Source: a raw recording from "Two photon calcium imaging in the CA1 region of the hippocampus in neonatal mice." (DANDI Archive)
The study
The authors image hippocampal area CA1 by two-photon microscopy in unanaesthetised, head-fixed mouse pups 5 to 12 days old, in most sessions recording spontaneous movements too, to ask how pyramidal cell and interneuron activity relates to the pup's movements and whether that changes with age.

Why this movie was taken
It is one recording of many, not chosen for what it shows, so it may be uneventful. It films the CA1 pyramidal cell layer of a GAD-Cre pup at postnatal day 9 during spontaneous activity, with no stimulus. Grey is GCaMP6s, virally expressed in pyramidal cells and interneurons, brighter when calcium rises; the tdTomato channel identifying interneurons is not shown. One panel, 1 µm per pixel (nominal, enlarged 2x). The excerpt lasts 59.43 s: 169 frames about 0.35 s apart, each averaging 3 raw frames, so fast changes are blurred. It was motion-corrected by the authors, edge-trimmed, lightly smoothed and shown at fixed contrast; movements can still shift the focal plane. Recorded movements: startles at 7.8, 11.3, 21.7, 27.5, 38.8, 43.0, 46.7, 52.6 and 57.6 s; a twitch at 17.4 s; a complex movement at 30.5-31.8 s.

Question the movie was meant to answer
Which cells change in brightness, when, and does this bear any relation to the pup's movements?

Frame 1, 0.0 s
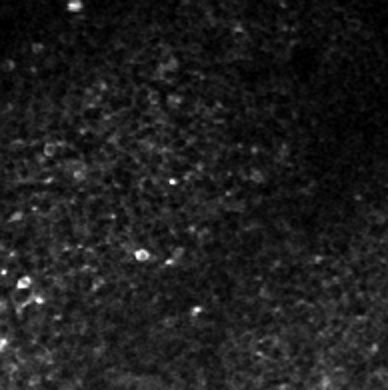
The CA1 pyramidal layer of this nine-day-old pup is mostly quiet in this first frame, with closely packed cell bodies carrying dim GCaMP6s and only a few standing out. Pyramidal cells, the excitatory output neurons, make up most of such a layer, while scattered interneurons release GABA onto their bodies and dendrites. Spikes open voltage-gated calcium channels, and the sensor brightens as calcium binds, then fades over a second or more, so it reports recent firing rather than single spikes.

In other work on newborn rodents, twitches and startles send sensory feedback through the cortex to hippocampus and trigger synchronous bursts there; that coupling changes as inhibition matures, around this age. The recording asks whether cells here fire around the pup's movements, the first of which comes at 7.8 s.

A few cells appear as bright rings around a dimmer centre, as expected when the sensor fills cytoplasm but is largely kept out of the nucleus. Smaller bright spots are probably processes or cells caught at their edge. One frame cannot tell recent firing from high sensor expression or raised resting calcium, and without tdTomato I cannot say which cells are interneurons.

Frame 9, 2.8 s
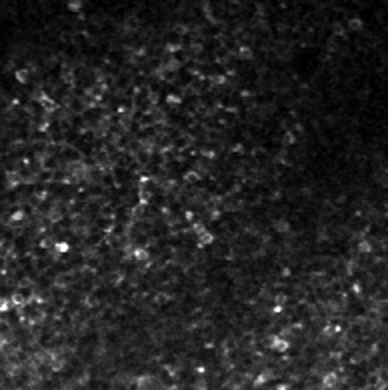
Between 2.1 and 2.8 s, many cells across this CA1 layer begin firing within about two frames of each other, well before the first recorded startle at 7.8 s. New rings and spots appear in several parts of the layer while established cells hold their positions and sharpness, so a calcium rise fits better than a focal shift. This is probably an internally generated network burst, driven by input from CA3, whose pyramidal cells excite one another, or from entorhinal cortex, though an unscored movement is possible.

Before that, activity was sparser and staggered. The brightest central-left cell peaked near 0.4 s as a ring-shaped neighbour joined it; both then faded over one to two seconds, so some of the brightness in the first frame was recent firing. The burst also lights a thin, beaded process, probably a dendrite or axon carrying calcium. Of two adjacent cells now active, one is already fading while its partner brightens, so recruitment is not perfectly simultaneous.

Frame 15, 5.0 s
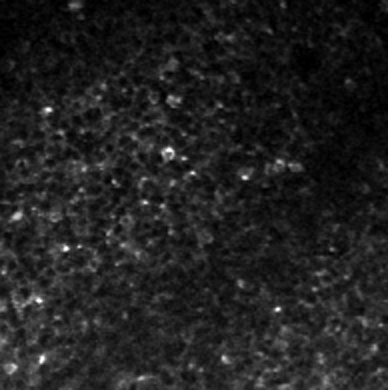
The burst is dying away, and firing is passing to small groups of cells, still with no scored movement. The cells lit at 2.8 s mostly dim over the next one to two seconds, as expected when spiking stops and calcium is pumped out. A ring-shaped cell at the lower left still brightens until about 3.2 s before fading, and two other rings join at 3.2 and 3.5 s, so recruitment has a late tail.

Near 3.9 s, three neighbouring cells right of centre light up together and stay bright to 5.0 s, perhaps through shared input. At 5.0 s a central cell abruptly becomes a bright ring while its surroundings stay dim, which argues for its own firing rather than a focal shift.

The beaded process loses its fine connecting segments but keeps a few bright points. A few compact cells stay bright throughout, which could be sustained firing or high resting fluorescence.

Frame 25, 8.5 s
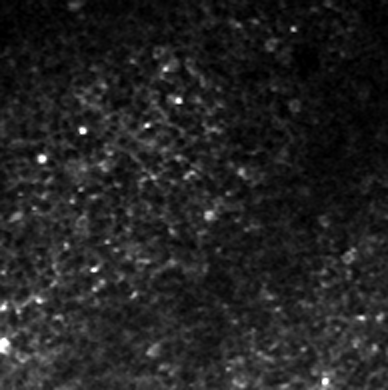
Before the startle, this CA1 network keeps producing small, loosely timed groups of active cells rather than another layer-wide burst. The central cell and the trio to its right fade by about 6.7 s. Meanwhile, at 5.7-6.0 s, ring-shaped cells at the lower left and right light up, along with thin beaded processes across the upper centre, probably dendrites or axons carrying calcium. The right-hand ring decays over some two seconds, still faint at 8.5 s, as expected after a brief spike burst.

A lower-left edge cell and a bottom-right spot are very bright by 7.4 s, before the scored startle at 7.8 s, so its sensory feedback cannot have triggered them.

A few cells do brighten just after it. The clearest is a compact upper-left cell, dim and flat for the first 7.8 s, which starts to rise at 8.1 s and is at full display brightness by 8.5 s. A delay of a few tenths of a second suits an early startle response. The layer also softens slightly at 8.5 s, so a focal shift is not excluded, and one startle cannot settle the movement link.

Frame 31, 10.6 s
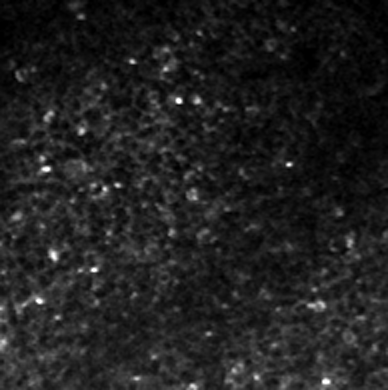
CA1 now fires as a staggered series of single cells, with no layer-wide burst in the three seconds after the 7.8 s startle. A ring-shaped cell near the top and the close neighbour of a bright upper-central cell light up at 8.8 s, then an elongated lower-left cell at 9.2 s and a crescent-shaped cell left of centre at 9.6 s. By 10.3-10.6 s, other cells join across the layer, including a ring near the centre and another at the upper left.

Each rises within about one frame while its neighbours hold steady, so these are probably separate spike bursts. The top ring fades within about a second, but the elongated cell stays bright, perhaps through repeated firing.

The two compact left-hand cells already bright at 8.5 s decline gradually, which favours calcium transients over the focal shift I suggested.

Onsets one to three seconds after the startle are too scattered to suggest one shared sensory volley; ongoing spontaneous activity explains them as well.

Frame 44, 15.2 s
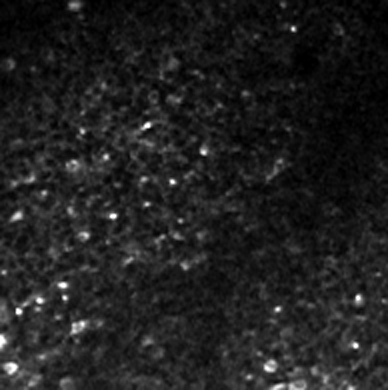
CA1 answers the 11.3 s startle with a few cells, falls quiet about two seconds later, then gathers a new group. The compact upper-left cell that lit up after the 7.8 s startle was still fading at 11.0 s; it jumps back to full brightness within the frame at 11.3 s and decays slowly from about 13 s. Its surroundings barely change, which favours spiking over the slight blur at 11.7-12.0 s, and a second rise tied to a startle makes it a candidate movement-linked cell. A cell near the centre is already bright at 11.0 s, so the startle's feedback cannot have started it.

Lower-left edge cells fire from 12.0 s and are strong by 12.7 s. The rest of the layer dims to a trough near 13.4 s, with few new onsets, perhaps through inhibition recruited by the preceding firing.

A cluster at the lower left then rises from 13.1 s to a peak near 14.2 s, with a thin process running from it, probably a dendrite or axon. By 15.2 s several rings and spots appear across the left and lower right. Four seconds after one startle and before the 17.4 s twitch, this is probably internally generated.

One lower-left spot with a short process barely changes, which favours high resting fluorescence over discrete bursts.

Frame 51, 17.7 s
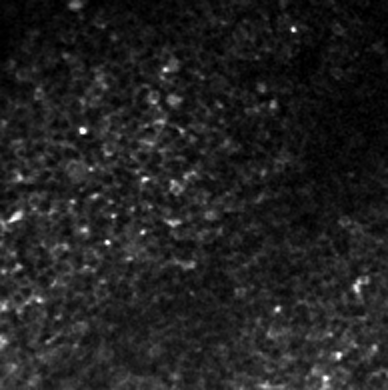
CA1 continues to recruit small groups in sequence, and the 17.4 s twitch adds a few cells, one of them familiar. At 15.6 s an upper-central cell lights up along with a thin, straight process, probably its dendrite or axon, and both then fade. At 16.3 s a ring beside it and several neighbouring cells on the left brighten together, the left group decaying over the next second. By 17.0 s two adjacent round cells in the upper centre are active, so all these onsets precede the twitch.

A branched structure at the lower right is bright by 17.3 s, too close to the twitch to order. At 17.7 s a central ring and a crescent-shaped cell newly brighten, and the compact upper-left cell, which had decayed almost to its resting level, jumps back to near full brightness within one frame. This cell also rose within a second of the startles at 7.8 and 11.3 s, so it now follows three movements of two kinds. Sensory feedback or a movement command copy could drive it, while the other newcomers resemble groups that arise without movement.

The lower-left spot I took for steady resting fluorescence has now dimmed, so that reading weakens; calcium decline or a slight focal shift could explain it.

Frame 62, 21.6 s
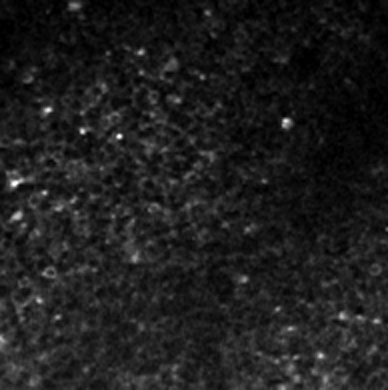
CA1 recruits a further group within a second of the 17.4 s twitch, then falls quiet. Between 17.7 and 18.4 s, two adjoining cells at the lower left become bright rings, nearby edge cells and a cell at the top border light up, and the compact upper-left cell stays at full brightness. An upper-central cell follows, peaking near 18.7-19.1 s. The ring pair fades over about two seconds, as expected when calcium clears after a brief spike burst. With the upper-left cell now following three movements, a delayed twitch response, perhaps sensory feedback, looks more likely for some of these cells, though similar clusters have formed without movement.

Almost no cells begin firing at 18.7-19.5 s, and the layer is dim by 19.8-20.2 s; reduced drive or inhibition recruited by the burst could explain this. From 20.5-20.9 s activity resumes: a round cell on the sparse right side and a left-edge cell with a short process brighten and are strong by 21.6 s. Both onsets precede the 21.7 s startle, so its feedback cannot have started them; spontaneous drive is likelier.

An elongated left-hand cell stays visible throughout, but it fades by about a third from its peak near 17 s, so high resting fluorescence is topped by real calcium changes.

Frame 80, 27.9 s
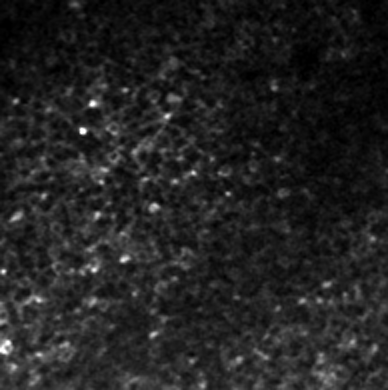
CA1 brightens within a second of both the 21.7 s and 27.5 s startles, with a lull between. At 21.9-22.3 s a burst of new onsets includes a lower-left ring that has fired before, nearby edge cells and a left-central pair. A lone ring right of upper centre follows by 23.7 s. Most fade by 24.8 s, as expected when spiking stops and calcium clears.

At 25.5 s a lower-central cell fires strongly, with only a ring and a few spots elsewhere. By 26.9 s rings and spots across the layer are active, before the startle, so its feedback cannot have recruited them; internal drive is likelier. By 27.9 s others join, including a round central cell and a thin oblique process, probably a dendrite or axon, though the layer is at its softest here and a focal shift may contribute.

The compact upper-left cell responds both times. It was still decaying from the twitch at 21.6 s, turns upward at 21.9 s, falls to its resting level by 26.9 s, and jumps back within one frame of the 27.5 s startle. It has now followed four startles and the twitch, each by about half a second or less. Its slow decay in place argues for spiking, so movement-linked input is the best explanation for this cell.

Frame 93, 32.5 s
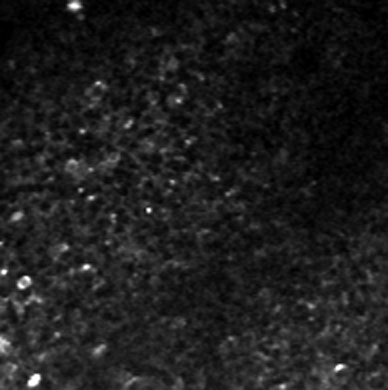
CA1 winds down the scattered activity around the 27.5 s startle, then recruits only a few strong cells around the complex movement at 30.5-31.8 s. Rings and processes across the layer stay active to 28.7 s and largely dim by 29.4 s, as calcium clears. A lower-left cell is bright by 30.4 s, just before the scored onset, and fades over two seconds.

During the movement, a bottom-left cell is very bright by 31.1 s, and a neighbouring ring, faint at 30.4-31.1 s, fires strongly by 31.5 s, its dark nucleus sharply outlined. Both remain bright at 32.5 s, so sensory feedback or movement-related drive is possible, though similar isolated firing occurs without movement. A top-border cell, brightening since 28.7-29.4 s, follows neither event closely.

The compact upper-left cell stays at full brightness until about 29.4 s after the startle, then declines through the complex movement with at most a brief pause and no new jump. Its link may therefore be to abrupt, jerk-like movements such as startles and twitches rather than to all movement. The layer blurs briefly at 30.8 s without brightening this cell, which also argues against a focal origin for its earlier rises.

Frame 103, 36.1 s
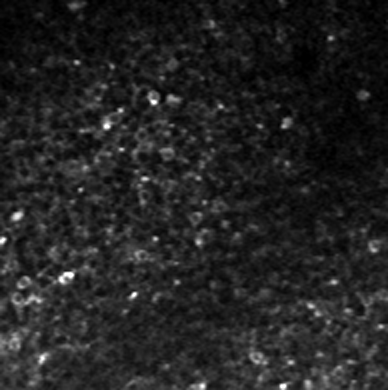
CA1 goes quiet after the complex movement, then recruits cells in a staggered series with no scored movement between 31.8 and 38.8 s. Through 33.6 s few new cells fire, although two small spots left of centre brighten. The bottom-left cell and the ring near it, active during the movement, have largely decayed by 34.3 s.

At 34.3 s two central rings light up together. By 35.0 s they are joined by an upper-central cell, a compact cell to its left and a neighbour just below the lower ring, which strengthens at 35.4 s as the first two fade. By 36.1 s firing includes two cells on the sparse right side, a bright lower-left pair and a lower-right ring. Rising and falling cells lie side by side, so this is probably internally driven sequential firing rather than a focal shift.

The lower-left ring that fired during the movement brightens again at 35.4 s, more weakly and without one, so its earlier firing is weaker evidence for a movement link.

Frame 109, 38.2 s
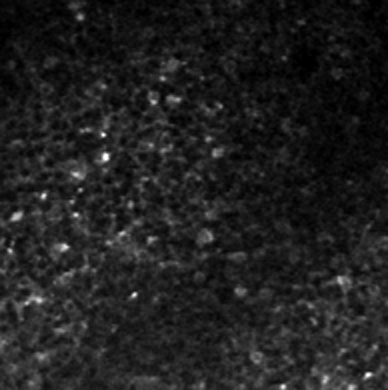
CA1 reaches one of its brightest states at 36.4-37.5 s, with cells active across the whole layer and no movement scored, then falls quiet together before the startle at 38.8 s. A compact cell right of lower centre fires at 36.4 s and fades over nearly two seconds, while a beaded process curving between central cell bodies brightens at 36.4-36.8 s and is mostly lost by 37.5 s. It is probably a neurite briefly filling with calcium, though whether dendrite or axon is unclear.

The bright lower-left pair declines from 36.8 s as a cell just above it lights up at 37.1 s and a round central cell strengthens by 37.5 s. At 37.9 s a compact left-hand cell, a spot just above it and a top-border cell brighten within one frame. These are almost the last: by 38.2 s new firing has all but stopped and the layer dims as calcium clears. The lower-left rings fade gradually over one to two seconds, as expected after spike bursts.

This broad activity matches the 2.8 s burst in overall brightness and ends before the startle, so feedback from it cannot be the cause; internal drive is likelier. The compact upper-left cell stays near its resting level throughout.

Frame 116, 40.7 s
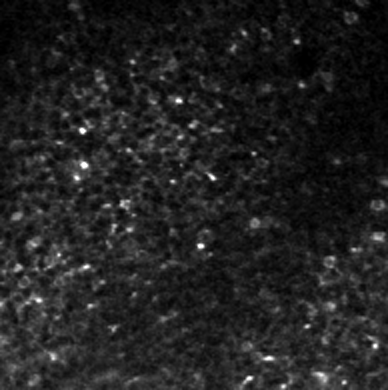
CA1 shows its clearest movement-associated activation so far, with a staggered wave of firing building over roughly one to two seconds after the 38.8 s startle. Up to 38.9 s no new cells join and those active beforehand fade, including the compact left-hand cell. At 39.3 s the compact upper-left cell starts to rise from its resting level, and by 39.6 s it is bright along with a left-central cell and several lower-left cells. Rings at the upper right and right edge join by 40.0 s, a left-central cluster and a spot beside the round central cell strengthen by 40.3 s, and a cell right of centre follows by 40.7 s.

The abrupt change of active cells by 39.6 s could include a focal shift, but the later stepwise additions beside steadily bright cells favour real firing. The upper-left cell has now followed five startles and the twitch, and its slower rise here comes without obvious blurring. Sensory feedback relayed through entorhinal cortex and CA3 could produce such a delayed build-up. For the wider population coincidence remains possible, because the 2.8 s burst and the 36.4 s peak arose without a scored movement.

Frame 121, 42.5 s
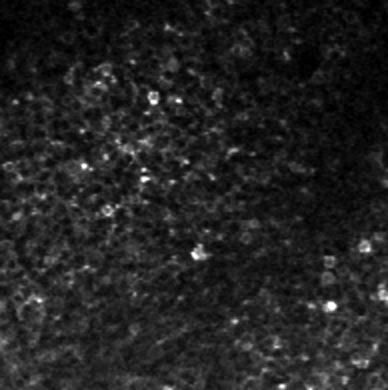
CA1 keeps building for over three seconds after the 38.8 s startle: new cells join faster than old ones fade until 42.1 s, when more sites are active than at any earlier moment. At 41.0 s a lower-right cell becomes very bright, with a ring just above it and a right-edge cell, while a ring joins the left-central cluster. A left-edge ring and a compact left-central cell follow at 41.4 s. Meanwhile the compact upper-left cell declines over nearly two seconds, as expected when calcium clears, so its response ends while the wave continues.

At 42.1 s an upper-central ring and a left-central ring fire within one frame, and fine crossing processes, probably dendrites or axons, light up between them. A cell below centre, rising since 41.0 s, is now strong, and another right-hand cell is bright by 42.5 s, as the layer as a whole begins to dim.

Neighbours dim and brighten independently, which favours sequential spiking over a focal shift. The latest onsets come over three seconds after one startle and before the next at 43.0 s, so a brief sensory volley cannot drive them directly; network drive that outlasts it, or internally generated activity, is likelier.

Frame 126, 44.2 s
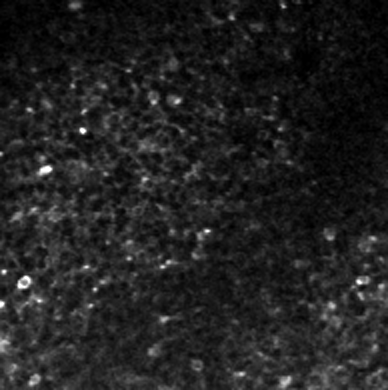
CA1 adds a new set of cells from about half a second to just over a second after the 43.0 s startle, a delay like that after the 38.8 s one. The upper-central and left-central rings were already fading by 43.2 s and the cell below centre declines too, as calcium clears.

A small spot left of lower centre is bright by 43.2 s, followed at 43.5 s by the compact upper-left cell, which jumps within one frame, and a left-edge cell. At 43.9 s a lower-left ring and a compact left-hand cell appear faintly, then become very bright by 44.2 s, and a right-hand cell strengthens alongside them. The ring is the one that fired after the twitch and the 21.7 s startle and during the complex movement.

The layer softens at 43.2-43.5 s, so the startle probably shifted the focal plane, which could explain some gains and losses. The steep rise of the ring and compact left-hand cell after sharpness returns, beside steady neighbours, fits spiking better. The upper-left cell has now followed every startle so far and the twitch, so sensory feedback or another movement-linked input is a good explanation for it; for most other newcomers, staggered spontaneous firing remains plausible.

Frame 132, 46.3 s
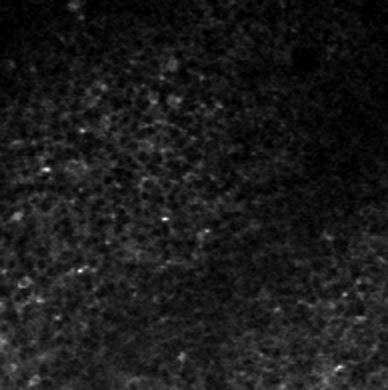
CA1 falls into its quietest spell so far, as the cells recruited after the 43.0 s startle clear their calcium and almost no others replace them. The lower-left ring and the compact left-hand cell stay very bright at 44.6 s, then fade smoothly over the next 1.7 s, as do the compact upper-left cell and several right-hand cells. The ring keeps its position and dark nucleus while dimming. That steep rise and slow decay supports a real spike burst over the focal shift considered earlier. A branched process beside it fades less.

The few newcomers are small: a bottom-right spot strengthens from 45.3 s, another on the right appears at 45.6 s, and a central spot, a lower-central spot and part of a beaded lower-left process, probably a neurite, light up at 46.0 s. All precede the 46.7 s startle, so its feedback cannot have caused them. The lull could reflect reduced drive or lingering inhibition; these signals cannot separate the two. A thinning of new onsets about two seconds after movement also followed the 11.3 s startle, the twitch and the complex movement.

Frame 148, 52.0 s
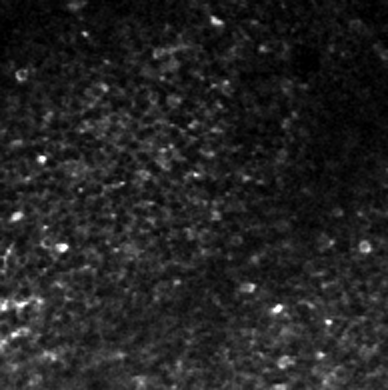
CA1 leaves its lull with the 46.7 s startle, then builds to a layer-wide brightening before the next one. From 46.7-47.0 s the lower-left ring and the compact upper-left cell rise again and are bright by 47.4 s, with a bottom-left cell and a left-central spot. The layer blurs briefly at 47.0 s, but both cells decay in place over two seconds, as spiking cells should. The upper-left cell, though weaker this time, has now followed all seven startles and the twitch. By 48.1 s a strong ring appears on the sparse right side, along with scattered central spots.

Firing then passes between lower-left neighbours: a second ring, faint at 48.1 s, peaks near 48.8 s as the first fades, and a third between them is bright by 50.2 s. Shared CA3 input could link them, though chance is possible.

At 52.0 s sites light up across the layer within one frame, including a compact left-hand cell, an upper-left ring, a right-hand ring and several lower-right cells, and overall brightness approaches that of the 2.8 s burst. The 52.6 s startle comes later, so its feedback cannot have recruited them; internal drive is likelier, though preparatory activity is not excluded. At the lower left, rings give way to bright processes, so a focal shift may contribute there.

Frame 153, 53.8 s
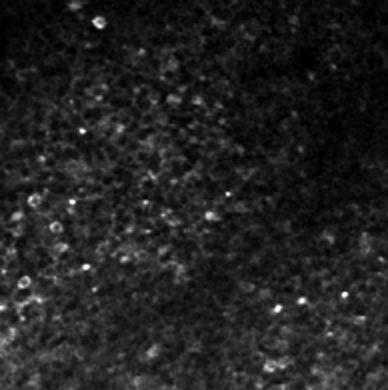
CA1 passes from the broad activity before the 52.6 s startle to another set of cells about a second after it, much as it did after the previous three. The compact left-hand cells and the upper-left and right-hand rings active beforehand fade from 52.7 s as calcium clears. A V-shaped central structure, perhaps a branching neurite or two touching cell edges, is bright at 52.7 s and mostly lost by 53.8 s. By 53.4 s two left-hand rings appear within one frame, with a central cell and a lower-right spot. The familiar lower-left ring and one near the top, both faint at 53.4 s, are strong by 53.8 s. The compact upper-left cell rises from 53.1 s and peaks at 53.8 s, more gradually than before.

The layer softens at 52.7-53.1 s, so returning focus could explain some of the 53.4 s arrivals. The rings that brighten after sharpness returns favour spiking.

Delayed sensory feedback becomes a stronger possibility with this repeat. Most participants change from one startle to the next, but the upper-left cell has followed all eight startles and the twitch, and the lower-left ring brightened after three in a row. Similar handovers of other cells still occur without movement.

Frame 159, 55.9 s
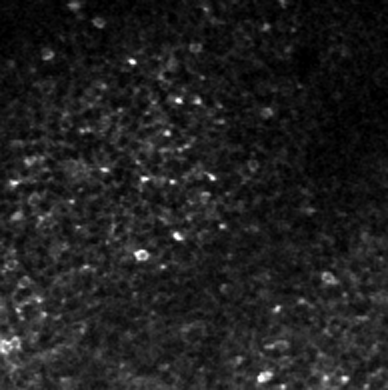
CA1 lets the cells recruited after the 52.6 s startle decay, fires a few cells one after another, then gathers a broader group by 55.9 s, before the next startle at 57.6 s. The two upper left-hand rings fade first, while the lower-left ring peaks at 54.1 s and declines over nearly two seconds as calcium clears.

Meanwhile an upper-central cell lights up at 54.1 s, and a ring to its right strengthens by 54.5 s. A ring left of lower centre fires within one frame at 54.8 s, dims slightly and brightens again at 55.9 s, probably a second spike burst. A bottom-left edge cell follows at 55.2 s and its neighbour by 55.5 s.

At 55.5-55.9 s, compact spots brighten through the centre and upper centre, with a bottom-right cell and a right-hand ring. Steady neighbours argue against a focal shift. Coming about three seconds after one startle and before the next, this loose co-activation is probably internally driven, which again weakens a movement-specific reading.

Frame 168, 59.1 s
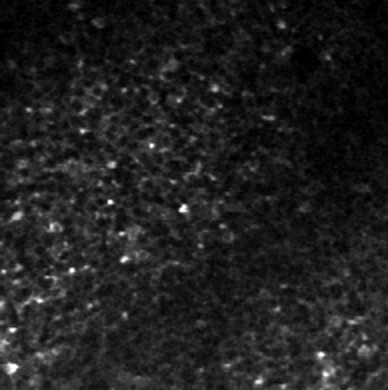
CA1 recruits its strongest cells before the last startle at 57.6 s and adds a modest, staggered group afterwards. As the ring left of lower centre slowly clears its calcium, its immediate neighbour starts to brighten at 56.6 s and is strong by 57.0 s, perhaps through shared input. A ring right of centre and a bottom-left cell are bright by 56.6 s, a left-hand cell by 57.0 s and a compact left-central cell by 57.3 s. Feedback from this startle cannot have started them.

The compact upper-left cell, at its resting level until 57.7 s, roughly doubles in brightness at 58.0 s, peaks at 58.4 s and then decays. It has now brightened after all nine startles and the twitch, each time beginning within about half a second. A consistent movement-linked input to this cell is therefore well supported, whether sensory feedback or a signal sent with the movement.

Several compact upper-central spots fade by 58.0 s, where calcium decline or a focal shift could contribute. A left-hand ring and two small spots are bright by 58.7 s, and a central cell fires within one frame at 59.1 s. For the population as a whole, continuous, probably internally driven firing dominates, with a modest rise after movement.

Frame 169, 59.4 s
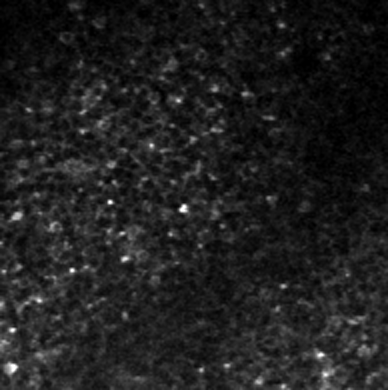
CA1 ends the recording much as it has behaved throughout, with a few scattered cells active and no layer-wide burst almost two seconds after the last startle. The central cell that lit up at 59.1 s stays equally bright and in place at 59.4 s, as expected if its calcium is still high after a spike burst, since GCaMP6s fades over a second or more.

Other gains are weak and dispersed: faint rings appear near the upper edge, and small spots strengthen in the upper centre, centre and right of centre, while a curved process below centre, probably a neurite, dims. These could be the start of another small staggered group, but one frame cannot separate that from noise or a slight focal shift, so they add nothing firm to the movement question.

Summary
CA1 in this nine-day-old pup kept up continuous, mostly sparse firing, passed between changing small groups of cells. GCaMP6s brightened within one or a few frames as spiking let calcium in, then faded over one to several seconds. The layer as a whole rose and fell every few seconds. It was brightest at about 2.8, 36.4 and 52.4 s, each rise starting without a scored movement and so probably driven internally. The broadest build-up after a startle ran from 39.3 to 42.1 s, with smaller recruitments after the twitch and several other startles. Only a few strong cells fired during the complex movement. Lulls came near 13, 20, 25, 33, 39 and 46 s. Against this shifting background, one compact upper-left cell brightened after every startle and the twitch. Input from CA3 and entorhinal cortex probably sustained the firing while inhibition limited its spread, but neither was measured.

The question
The movie answers this better for one cell than for the population. Scattered rings and compact cells brighten, with mostly changing membership. The exception is a compact upper-left cell, flat for the first 7.8 s, that rose after all nine startles and the twitch, starting within about half a second, and decayed over seconds. No site matched more than seven of the ten when the movement times were shifted by over a second. It did not respond clearly to the complex movement, and its few other rises were small. Its surroundings barely changed, so focal shift is an unlikely cause. A lower-left ring followed the twitch and several startles, but also fired without movement. Across the layer, new onsets were about 1.6 times their average 0.35-0.7 s after startles and the twitch, a level that randomly shifted times reach in about 1% of cases. This link is modest: many cells fired before startles and the brightest periods began without movement. Blur at startles and 0.35 s averaging limit timing, and interneurons cannot be identified here.

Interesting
1. The upper-left cell behaves as a reliable detector of abrupt movements. It could be an interneuron or pyramidal cell receiving sensory feedback, as somatosensory stimulation can evoke hippocampal bursts in neonatal rats (PMC10217913), or a motor or arousal signal. Confidence in the coupling is high for this minute, low for the cause; its responses weakened from 38.8 s on. Test: check tdTomato, follow it through the full recording, and stimulate the limbs passively.

2. New onsets fell to about half their average 1.4-2.5 s after movements, most clearly after 11.3, 17.4, 31.8 and 43.0 s, though not after 38.8 s. This could reflect feedback inhibition, depleted drive or refractory cells; confidence is moderate for the pattern, low for the cause. Test: average over many movements with tdTomato-identified interneurons, then silence those interneurons.

3. An elongated left-hand cell stayed visible from 0.0 to 59.4 s yet roughly doubled in brightness near 3.5, 17, 35-37 and 52 s. High sensor expression or resting calcium with calcium changes on top, perhaps in an interneuron, would explain this. I am fairly sure of its persistence and slow changes, not its cause. Test: check tdTomato, then combine targeted electrical recording with imaging.

